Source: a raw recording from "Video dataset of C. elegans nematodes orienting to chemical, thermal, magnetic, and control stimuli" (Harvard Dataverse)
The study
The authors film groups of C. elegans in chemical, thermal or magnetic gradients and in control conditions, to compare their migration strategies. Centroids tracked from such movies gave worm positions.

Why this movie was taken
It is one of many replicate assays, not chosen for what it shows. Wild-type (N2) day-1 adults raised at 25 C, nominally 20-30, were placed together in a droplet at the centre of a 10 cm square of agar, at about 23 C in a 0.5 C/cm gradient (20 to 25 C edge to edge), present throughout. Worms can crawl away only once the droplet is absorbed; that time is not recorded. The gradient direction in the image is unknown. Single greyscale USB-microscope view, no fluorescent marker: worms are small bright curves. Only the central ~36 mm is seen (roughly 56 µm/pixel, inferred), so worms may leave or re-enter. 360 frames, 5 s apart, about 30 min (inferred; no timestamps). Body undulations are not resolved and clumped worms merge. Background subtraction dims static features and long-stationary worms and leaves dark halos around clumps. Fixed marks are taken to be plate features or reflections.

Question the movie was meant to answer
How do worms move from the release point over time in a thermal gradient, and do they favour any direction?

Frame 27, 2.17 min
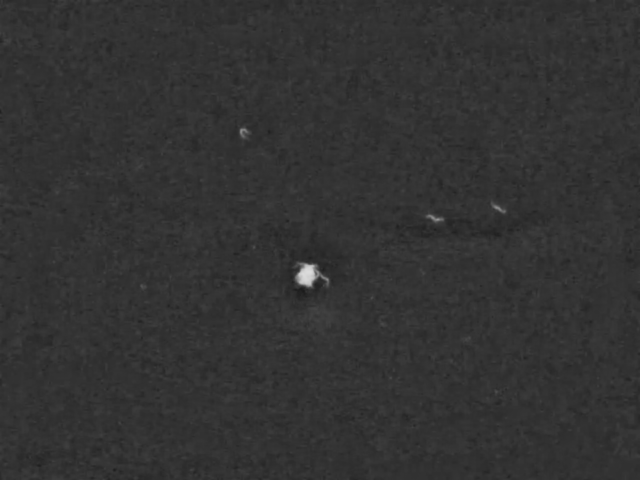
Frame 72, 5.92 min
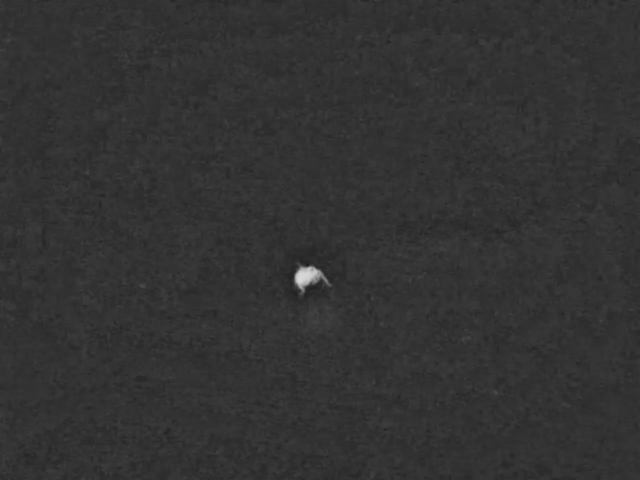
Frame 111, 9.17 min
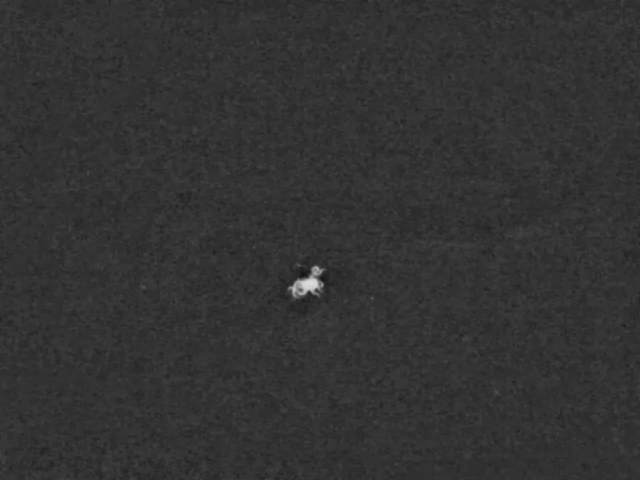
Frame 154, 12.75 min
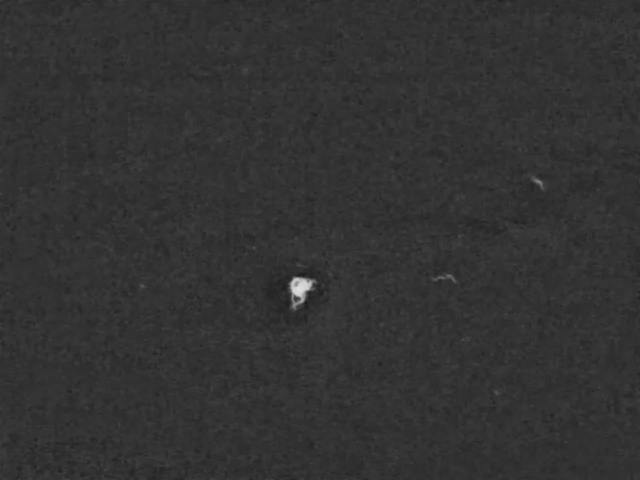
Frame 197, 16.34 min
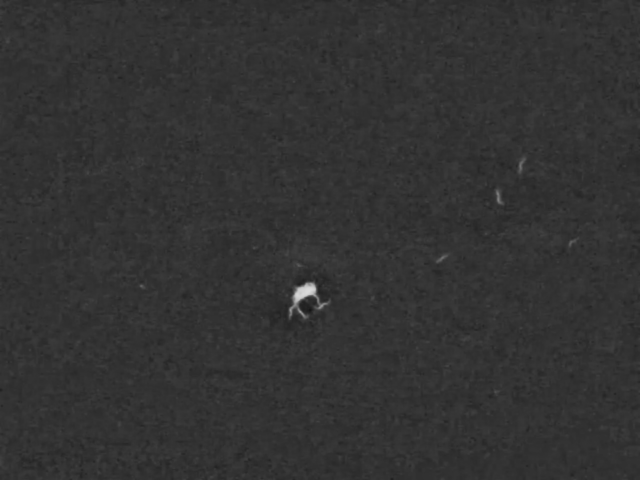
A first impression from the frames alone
The whole clump creeps about 1.5 mm in one direction instead of holding its place. My notes say the clump holds its place. Across the sheets, however, its bright core moves steadily one way, by roughly 1.5 mm at the inferred scale between about 0.8 and 24-28 min. A fixed speck and a faint arc beside it stay put, so the plate or camera did not shift. The drift is nearly at right angles to the side where most freed worms sit. It could be a collective crawl of bound worms, a shared water film being dragged or receding, or selective loss of worms from one edge. Each implies something different about what holds the clump, and a tracked release point would be biased. The drift is seen in the frames; its cause is a guess.

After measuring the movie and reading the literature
One worm clump slides about 1.5 mm on agar
In one of six movies, a ball of worms that had not yet come apart stayed still for about six minutes and then shifted as one body by more than its own width, while marks on the plate stayed put; what moved it is not known.

What moved the clump is untested: telling worm pulling from water transport needs a dead-worm clump or dyed liquid, which these files do not contain. The movement itself is clear, in one of six movies.

Worms arrive in a droplet and are expected to crawl off once it is absorbed. Here most stayed in one bright ball, and the ball travelled. Tracked in all 360 frames, it held its place from 0.8 to about 6.5 minutes, then moved down the image, ending 28 px away (1.6 mm at the inferred scale). From about 20 minutes its typical footprint no longer overlapped where it began. The background registered at zero shift, and a mark exposed as the ball left it stayed within half a pixel. Simulated processing leaves a still disc still and stretches a 30 px move to 32.6 px, so 1.4-1.6 mm is fair. The first reader's size and direction are right; 'from 0.8 min' is wrong, and the arc used as a reference appears only after about 22 minutes.

Loss of worms from one side cannot be the main cause of the early drift: the ball moved 8.8 px at unchanged area with both edges advancing, while sampled frames 66-111 show no free worm nearby.

I lean towards pulling by the worms, 45%. Drift began as the ball loosened, the leading edge extended first, and speed rose with reshaping (detrended r = 0.51). Against it, reshaping was lowest just as drift began, the link weakens to 0.38 with steadier steps and is absent or weak in the other five movies, and other clumps loosened without sustained drift. Protruding bodies did not predict the next step. A water film, 37%, stays open: the lab earlier wicked liquid away with paper, and no film edge can be seen.

There is no good evidence that the ball followed temperature. It went down while freed worms lay mostly to the right; the gradient direction is unknown. A randomised-direction test gives p = 0.007 or 0.05, uncorrected. Of five other movies, none showed sustained drift: LINTTX_9 moved 18.6 px, no straighter than random wander; two controls and another thermal plate stayed within about 9 px.

Moving worm clusters are known. The nearest paper has about 40 npr-1 mutants on food, where N2 did not do this; others use thousands of N2 on bacteria, dauer networks or blackworms. What is left is one N2 clump in a new setting. I could not read the preprint. A fixed release point would be off by up to about 1.6 mm for late leavers here.

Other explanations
1. Passive transport by a shared water film (spreading, receding, uneven absorption or wicking, tilt): about 37%. For: worms arrive in a droplet; the lab's earlier protocol released worms by wicking liquid with filter paper; reshaping was low at onset; drift is particular to one plate. Against: still for about 6 min, then over 20 min of motion with x zigzag; the mark (299,265) did not move, though it may be fixed to the agar. No film edge is visible.
2. Collective thermotaxis of the clump: about 7%. Against: in this movie freed worms lie to the right (mean bearing 9 degrees, 90 = down) while the clump goes down (about 88 degrees); gradient direction unknown; LINTTX_2 barely moved. For: in LINTTX_9 drift and freed worms both point right.
3. Selective loss from one edge, or exchange of members: about 8% as the main cause. Against: 8.8 px translation at constant area in a stretch with almost no free worms, both edges moving, no final overlap with the start. It may add to the shift after 20 min, when area falls and worms are near the clump.
4. Camera or plate shift, or display artefact: about 3%. Against: registration and specks fixed; simulated processing adds at most about 3 px.

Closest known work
Nearest: PMC6522220 (opened, passages): about 40 npr-1 worms on food form a cluster that moves as a persistent random walk at a steady speed. Same: a small C. elegans cluster moves as a unit. Differs: npr-1, on food, linked to food depletion; N2 worms there dispersed without collective movement. Left as new: one N2 clump moving on an assay plate after droplet release, cause unknown.
PMC7202895 (opened, passages): thousands of N2 form an aggregate that gains motility and swarms, only on a bacterial lawn. Differs: density and food.
PMC6379388 (opened, passages): dauers form moving networks on several substrates, including food-free agar; water surface tension holds worms together against muscle force; two collided worms travelled together for at least 620 s. Same: capillary binding. Differs: dauers at huge density, bundles rather than one compact ball.
PMC10523214 (opened, passages): review of blackworm blobs that locomote by pullers in front and wigglers behind, in response to temperature or spontaneously. Differs: annelids.
PMC10495593 (abstract only): tubificine blobs migrate through confined spaces.
PMC4525075 (opened, passages): release method only.

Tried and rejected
Camera/plate shift: rejected. Processing creating the drift: rejected by simulation, up to about 3 px inflation. Selective edge loss: rejected for the early drift. Protrusion direction predicting movement: no signal, no positive control. Loosening as a sufficient cause: not supported, other clumps loosened without sustained drift. Reshaping-speed link as a general rule: not supported in the other five movies. Rotation null for directedness: mixed, not corrected for six movies. General property of thermal plates: not supported. Gradient-axis comparison: impossible, direction unknown. Two searches on capillary clumping of nematodes returned nothing closer.

